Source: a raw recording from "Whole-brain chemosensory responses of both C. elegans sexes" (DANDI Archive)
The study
Adult C. elegans hermaphrodites and males (NeuroPAL strain with GCaMP6s in all neuronal nuclei) were held in a U-shaped microfluidic trap while food, pheromone, odour, salt, osmotic and toxic cues flowed past the nose in random order, each for 15 s followed by 45 s of buffer. The collection was made to compare chemosensory responses across the brain between the sexes.

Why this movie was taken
It is one recording of many, not chosen for what it shows, and may be uneventful. One adult hermaphrodite (20220630_h7) gets 10 mM copper sulfate, a toxic cue, from 15.0 to 30.1 s, its first presentation in the recording; buffer flows before and after. Left panel: whole field, head on the right (nose up), tail on the left, mid-body out of view; green is GCaMP6s (brighter means more calcium), magenta a calcium-insensitive red nuclear marker. Small specks along the body can be gut autofluorescence. Right panel: the same head enlarged 2x, GCaMP6s alone in gray. Each frame is a maximum projection of 23 spinning-disk confocal planes, so depth is lost and nuclei can overlap. 160 frames, about 0.38 s apart, 0 to 59.77 s; 0.4 µm per pixel in the left panel. Contrast is fixed; motion and bleaching are uncorrected; neurons are not labelled.

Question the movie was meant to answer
Does the calcium signal of any neuronal nuclei in head or tail change around copper sulfate delivery, and if so where, when and in which direction?

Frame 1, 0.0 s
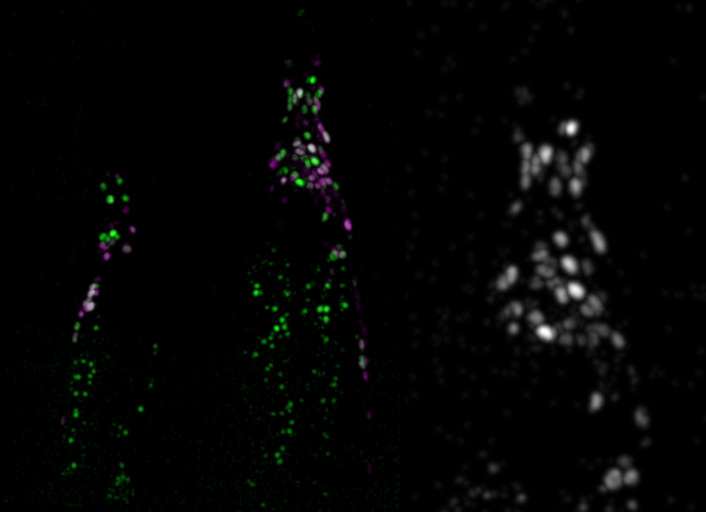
The animal's nervous system is resting in buffer, 15 s before copper first reaches the nose. Of the hermaphrodite's 302 neurons, those in view are the head ganglia, the start of the ventral nerve cord and the tail ganglia. The anterior ganglion forms the forward cluster of nuclei. Behind a sparser zone, where the nerve ring probably lies, sit the crowded lateral, dorsal and ventral ganglia, and a thin file of nuclei continues down one flank as the retrovesicular ganglion and cord. The scattered specks deeper in the body are probably gut granules.

Amphid neurons have cell bodies in the lateral ganglia and send ciliated dendrites to the nose. In other work copper excites the nociceptor ASH, among others, which drives command interneurons such as AVA toward reversal. The experiment asks which nuclei follow: GCaMP6s brightens as calcium enters with depolarization and dims as it falls.

Baseline is already uneven. One nucleus at the front of the anterior ganglion, two in the middle of the posterior cluster and one at its rear edge outshine their neighbours, and several tail nuclei are bright too. This could reflect tonic or spontaneous activity, or simply stronger reporter expression; a single frame cannot separate them.

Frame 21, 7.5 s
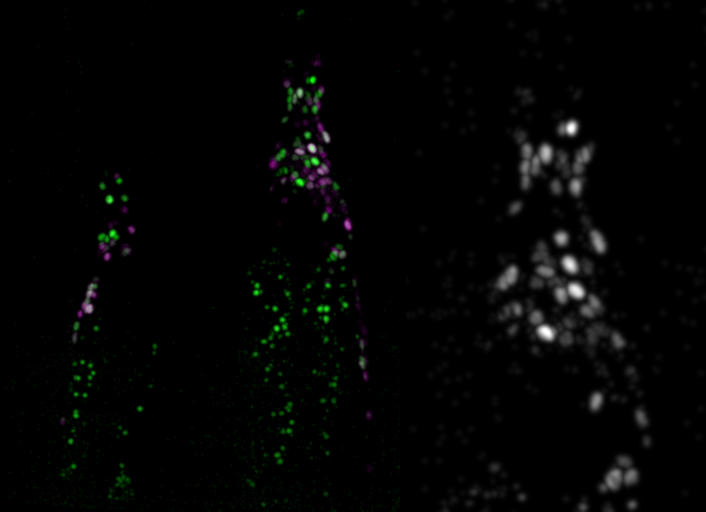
Without any stimulus, a group of neurons in head and tail switches its calcium level together between about 5 and 9 s, as in a spontaneous change of command state. The more anterior of the two bright mid-cluster nuclei dims by about a quarter over the first 5 s, then climbs past its starting level by 7.5 s. The elongated nucleus in front of it and the one beside it away from the nerve cord dip and rise with it. In the opposite direction, several nuclei at the rear edge of the posterior cluster toward the cord, and one small tail nucleus, lose about half their signal from 5 s. The rear-edge bright nucleus and most of the anterior ganglion do not join in. In other work the backward command neuron AVA and the forward-associated RME motor neurons alternate like this for long periods in trapped worms (PMC13661047); these cells are unidentified.

The marker labelled calcium-insensitive shows the same changes, and more strongly than the signal labelled GCaMP6s. Head nuclei stay in place, and neighbours change in opposite directions, so a depth shift explains this poorly. The two labels are probably exchanged in this file, with some calcium signal leaking into the one named GCaMP6s. The steadily bright nuclei would then mainly show expression, not tonic activity.

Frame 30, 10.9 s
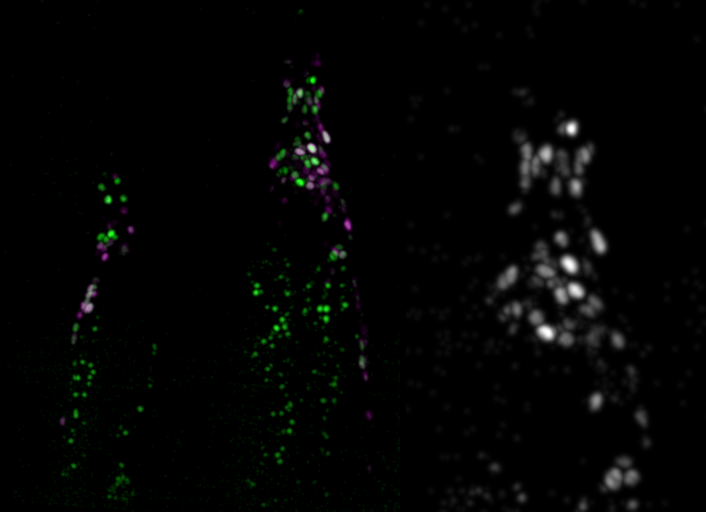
The spontaneous switch that began near 5 s now completes, still about 4 s before copper. The more anterior mid-cluster nucleus levels off by about 10 s at roughly 1.8 times its 5 s minimum, and the elongated nucleus in front of it and the one beside it reach new plateaus too. A dim nucleus beside the bright one at the rear edge, toward the cord, nearly doubles after 7.5 s, so its rise is probably real calcium entry rather than a small shift in position. Meanwhile the rear-edge nuclei toward the cord and the small tail nucleus keep decaying over several seconds, as nuclear GCaMP6s would after activity stops.

The tail slides sideways by about 0.7 µm between 5 and 10 s while the head stays still. A weak muscle contraction accompanying the change of state could do this, though nothing here measures muscle. This matters for the test: large coordinated changes occur without copper, so a later change must be judged by its timing at the switch and by whether it reverses.

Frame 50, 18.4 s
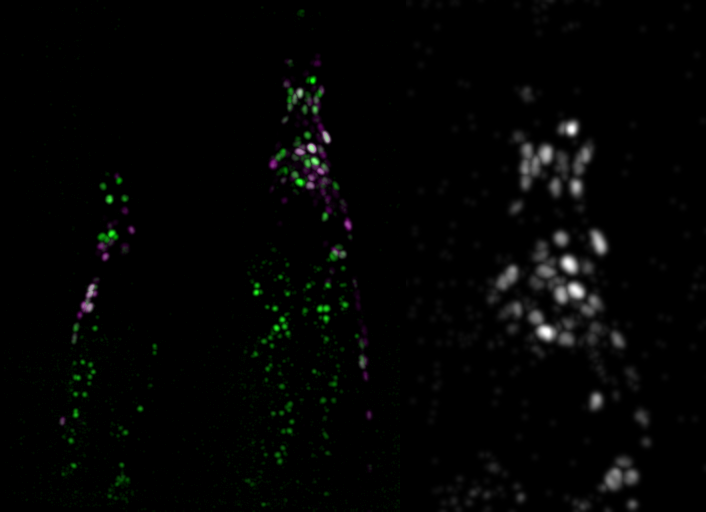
Copper reaches the animal and at least two neurons of the posterior head cluster respond within about 1.5 s of the 15.0 s switch, in opposite directions. A nucleus tucked against the rear of the posterior mid-cluster cell holds a low level until 16.5 s, then rises about fourfold by 18.4 s. A nucleus farther back on the cord side starts falling at 16.2 s and has lost about a third of its signal. A fainter nucleus between the two ganglia rises by about a third from 17.3 s. These changes are clear in the marker labelled calcium-insensitive, which has been behaving as the calcium signal, and hardly visible in the one labelled GCaMP6s. The head does not move, so they probably report calcium entering one sensory pathway and falling in another.

In other work copper raises calcium in ASH (PMC2996360), and chemosensory neurons divide into ON and OFF classes (PMC13661047). The rising cell could be ASH or another amphid neuron, but position in a projection cannot identify it.

The mid-cluster pair only holds its plateau. Two nuclei in the file at the front of the tail brighten at 11–13 s, before copper, so they belong to spontaneous activity.

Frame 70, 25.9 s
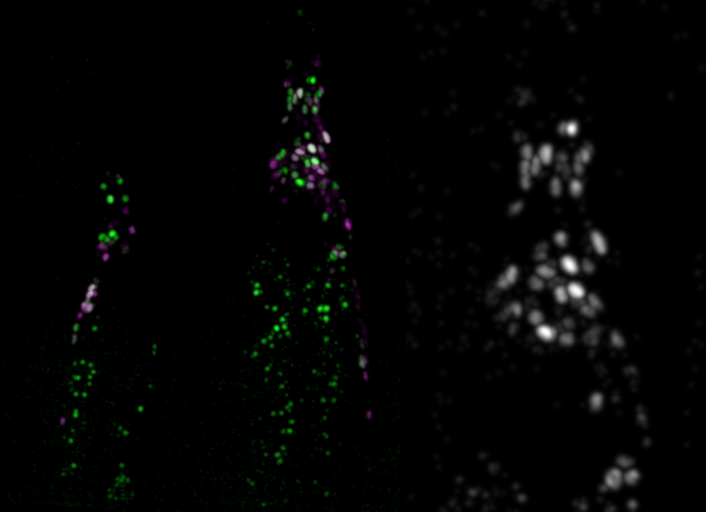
The copper response builds and spreads to more neurons of the posterior head cluster while copper flows. The early riser behind the posterior mid-cluster cell reaches about seven times its baseline by 25 s. The nucleus beside the mid-cluster pair, on the side away from the cord, starts at about 18.4 s, is half-way up by about 20 s and ends more than fourfold brighter. This one shows in both markers, roughly doubling in the signal labelled GCaMP6s, well beyond the noise of that nucleus before copper. Fainter nuclei along the side away from the cord follow from about 19 s. The nucleus on the cord side that fell at copper onset stays at about half its earlier level.

The staggered onsets, 1.5 s for the first cell and 3–5 s for the rest, suggest sensory neurons followed by slower sensory or downstream cells, though indicator delay also differs between cells. Sustained activity lasting the pulse is what an animal needs to keep track of a toxic cue. The cells are not identified, so ASH is only a candidate. The mid-cluster pair and the rear-edge bright nucleus hold steady, so the command-like state set before copper does not visibly switch.

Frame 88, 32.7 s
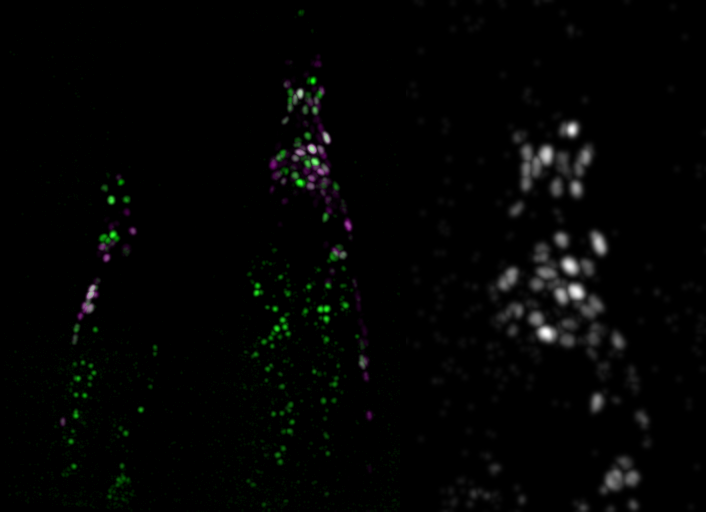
As copper is withdrawn at 30.1 s, the copper-excited neurons are already declining and others begin OFF responses. The early riser behind the posterior mid-cluster cell fades from about 27–28 s, before washout, so it probably adapts to the continuing cue. The nucleus beside the pair, away from the cord, also fades before washout but brightens briefly again at 31–33 s. The small nucleus between the ganglia drops back to its baseline by 32.7 s.

Two neurons on the cord side rise after the buffer returns. One, beside the anterior member of the pair, had been creeping up during copper and jumps by about half at 30.4–32.3 s, in both markers. The other is the cell that copper had silenced: it stays low until 31.6 s, then starts a steep recovery. Suppression by a cue followed by a rise on its removal is the pattern of an OFF-type chemosensory neuron. It gives the animal a signal that conditions have improved.

The head shifts by only about 0.3 µm at 31–33 s, too little to produce changes of this size in some neighbours and not in others.

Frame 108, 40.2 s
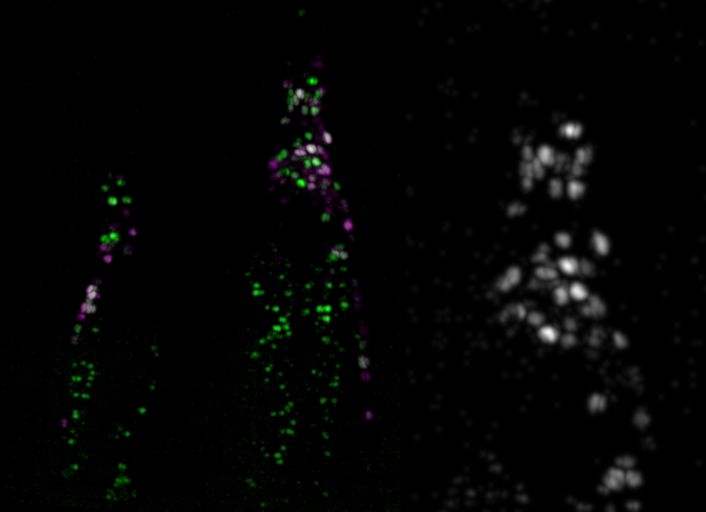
The OFF response completes in the seconds after copper. The nucleus on the cord side that copper had silenced keeps rising to about 36 s, reaching nearly three times its level during copper and well above its level before it, and stays there. Such an overshoot resembles the rebound of OFF-type chemosensory cells in other work, though the cell is unidentified. Its neighbour beside the anterior mid-cluster cell stays elevated. The copper-excited nuclei fall to about half or less of their 32.7 s levels, and a faint nucleus at the edge away from the cord dips and rises again rather than simply decaying. The mid-cluster pair, the rear-edge bright nucleus and most tail nuclei hold, so the broad command-like state does not switch.

The abrupt event at 40.2 s is mechanical. Nuclei in head and tail, and the gut granules too, become doubled or smeared sideways together, so tissue shifted while the focal planes were being collected. The shared direction could mean a small whole-body twitch or a jolt to the chip. The slight dimming of some nuclei at that moment, such as the isolated one behind the posterior cluster, is probably this blur rather than falling calcium.

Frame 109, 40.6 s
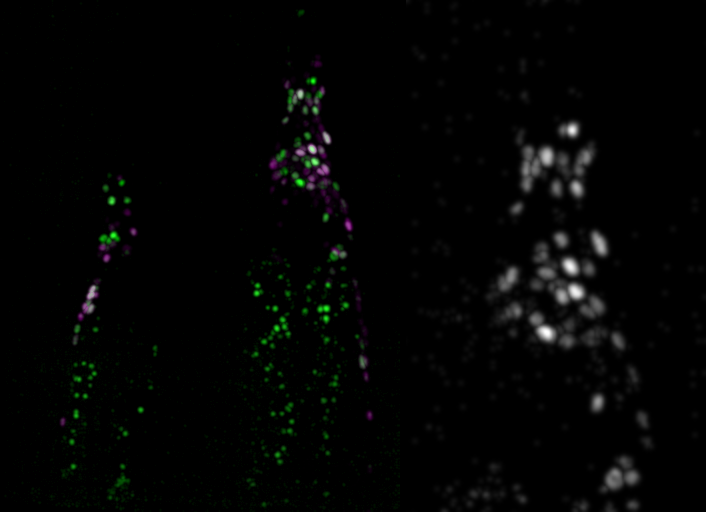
The nervous system's calcium pattern comes through the mechanical disturbance unchanged, so the event at 40.2 s was movement, not neural activity. Within one volume, nuclei in head and tail become single and compact again, close to their earlier places. The front nucleus of the anterior ganglion separates from its dimmer neighbour, and the isolated nucleus behind the posterior cluster becomes compact again. This supports the blur explanation: nuclear GCaMP6s usually takes longer than 0.4 s to fall and recover, and many unrelated cells sharpened together.

The mid-cluster pair and the rear-edge nucleus remain bright, and no cord or tail nucleus flares as it might after a strong motor command. Head and tail lie in separate arms of the trap yet were displaced and settled together, which probably favours a brief jolt to the chip or stage over a muscle twitch, though a twitch is not excluded. About 10 s after copper, the OFF-type nucleus on the cord side still holds its raised level, so the disturbance did not reset it either.

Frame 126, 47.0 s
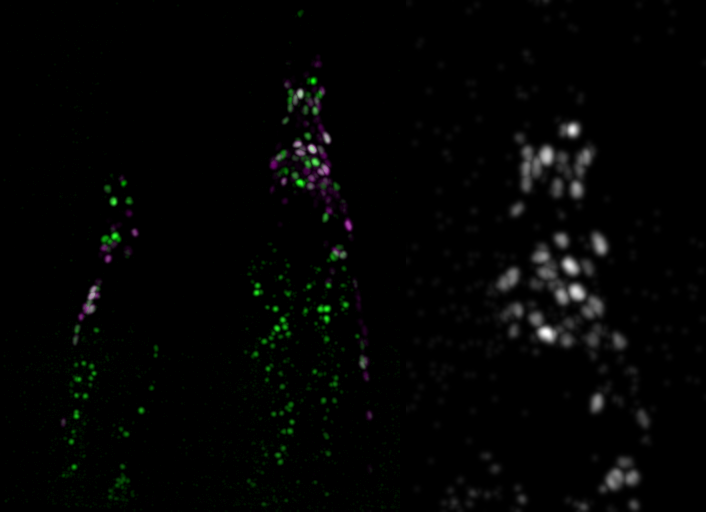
The nervous system begins a second coordinated change of state, 14–17 s after copper ends. The nucleus toward the front of the posterior cluster, away from the nerve cord, brightens steeply from about 43 s, reaching about six times its 40.6 s level in the marker that behaves as the calcium signal and about double in the signal labelled GCaMP6s. A fainter nucleus at the rear of the same side rises with it. From about 45 s the nuclei that had risen at 5–9 s, including the anterior mid-cluster cell, start to fall, and so do some in the anterior ganglion. A few nuclei that fell then begin to recover.

Both risers had also been active at the very start, before the first switch, so the animal seems to be returning to that state. The change is spread over several cells and its order is repeatable, which favours a spontaneous network switch over a late, direct response to copper removal; a delayed influence of copper cannot be excluded.

The OFF-type nucleus keeps its high level. The nucleus beside the anterior mid-cluster cell on the cord side declines from its rise at copper removal.

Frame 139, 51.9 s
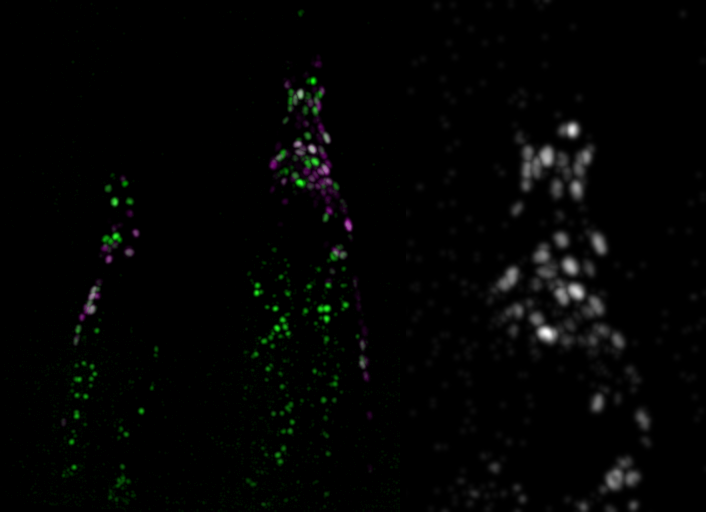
The second state change is now in full progress, about 22 s after copper ended. The nuclei that rose together at 5–9 s fall together: the anterior mid-cluster cell loses about a quarter of its signal by 51.9 s, and the elongated nucleus in front of it and the one beside it decline in step. The nuclei that had fallen then switch back on. Those at the rear edge of the posterior cluster toward the cord rise two- to threefold from about 49 s, and a small nucleus of the tail ganglia rises with them. That head and tail cells swap in opposite directions argues for a network state, probably a change of motor command, rather than a change in depth.

The tail jerks briefly at 47.4 s without the head, unlike the shared jolt at 40.2 s. This fits a small muscle movement as the state changes, though the cause is not measured.

The front nucleus that rose by 47.0 s largely holds its level, while the faint one at the rear of the same side dims again. The rear-edge bright nucleus and the OFF-type nucleus stay steady.

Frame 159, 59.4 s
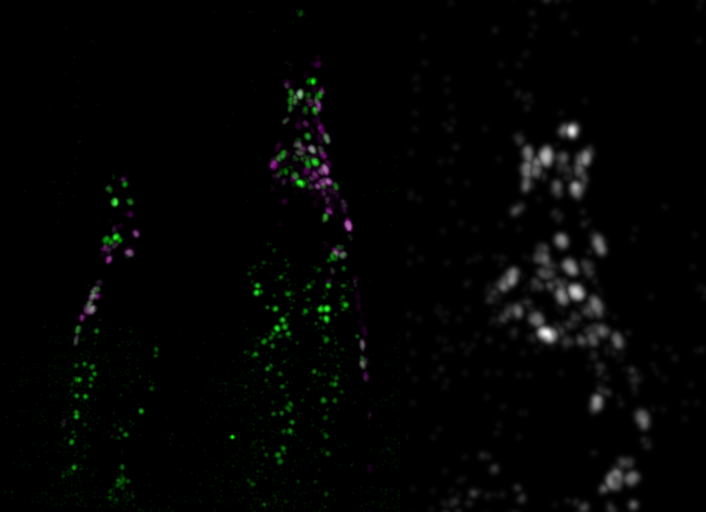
The switch completes and the animal settles in a state resembling its first seconds. The anterior mid-cluster cell declines further, to less than half its plateau during copper, with its front and side neighbours following. The rear-edge nuclei toward the cord and the small tail nucleus climb back to about their starting levels. Two groups that alternate twice in a minute, once before copper and once well after it, are best explained by a spontaneous change of command state, as other work reports in trapped worms (PMC13661047).

The nucleus toward the front of the cluster, away from the cord, declines gradually and then drops steeply from about 57 s to roughly half by 59 s, ending a transient of about 15 s. The marker labelled calcium-insensitive falls with it, as expected if that marker carries the calcium signal; a depth shift is less likely, because neighbouring nuclei rise at the same time.

The posterior mid-cluster cell and the rear-edge bright nucleus change little. The OFF-type nucleus stays well above its level before copper, so its change has outlasted the cue by almost 30 s.

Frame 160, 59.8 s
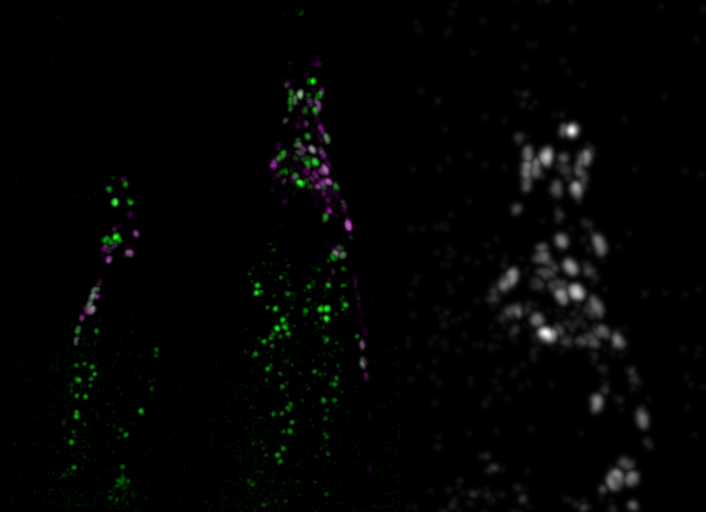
The nervous system does not visibly change in this last 0.4 s. The small differences between the two volumes are flicker, too fast to be calcium entering or leaving a nucleus. The animal ends close to its starting state: the rear-edge nuclei toward the cord and the small tail nucleus are active again, and the anterior mid-cluster cell and its two companions are low.

Two kinds of activity therefore ran through the minute. A small set of posterior-cluster neurons followed copper: some rose within 1.5–5 s of its onset and declined from late in the pulse, while one fell at onset, recovered after removal and overshot. A larger set switched together at 5–9 s and back at 45–53 s, independently of the cue. Deciding which copper followers are ASH or other amphid neurons needs identified nuclei in the full volumes and repeated presentations.

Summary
Amphid neurons sense chemicals through cilia at the nose and pass signals to head interneurons and command neurons, while phasmid neurons sense at the tail. Over this minute the hermaphrodite's nervous system did two things. A large group of head and tail neurons switched state spontaneously, and a small group in the posterior head cluster followed copper.

Before copper (0–15 s), the anterior member of the bright mid-cluster pair and its companions rose at 5–9 s while rear-edge nuclei and a small tail nucleus fell. During copper (15.0–30.1 s), one nucleus rose from 16.5 s and others from 18–20 s, while one on the cord side fell from 16.2 s. After removal that cell recovered from 31.6 s and overshot. At 40.2 s, tissue movement smeared head and tail together for one volume. From 43–53 s the state switched back.

A caution on the labels: the marker called calcium-insensitive changes more than the signal called GCaMP6s, in single nuclei, in both directions and in step with the cue. The two are probably exchanged in this file, with some leakage between them. Odour and salt recordings of other animals behave the same way.

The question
Yes, probably. In the posterior head cluster, a nucleus behind the posterior mid-cluster cell rises about sevenfold (onset 16.5 s, peak near 25 s), and one beside the pair, away from the cord, rises more than fourfold (onset 18.4 s), doubling even in the signal labelled GCaMP6s. Both begin to decline before washout. One nucleus on the cord side falls by nearly half within 4 s of onset, stays low through the pulse and reaches almost three times that level by 36 s; another beside the anterior pair member jumps at 30.4–32.3 s. No tail change is clearly tied to copper. The evidence is timing at both switches without head movement at onset. The limits are one trial, unidentified cells, the uncertain labels, and a background of spontaneous change that a buffer-only recording also shows.

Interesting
1. One neuron is silenced by copper and overshoots when it is removed, remaining high for the rest of the minute. It could be an OFF-type chemosensory neuron, or an interneuron inhibited by the nociceptive pathway. Confidence in the change is high; its cause is a guess. Identify it by NeuroPAL and test it across the repeated presentations and with synaptic release blocked.

2. Copper excites its followers in sequence, the first after about 1.5 s and others after 3–5 s, without flipping the command-like state. The sensory signal may be gated by the state the animal is already in, or one pulse may be too weak to tip it. Confidence in the order is moderate. Compare trials that begin in each of the two states.

3. Head and tail neurons alternate as two opposed groups, and the tail moves slightly at each switch (5–10 s and 47.4 s). This resembles the forward and backward command states known from other work (PMC13661047). Confidence in the switch is high and in its meaning moderate. Check AVA and RME over the full recording, and check the channel order against the raw data.

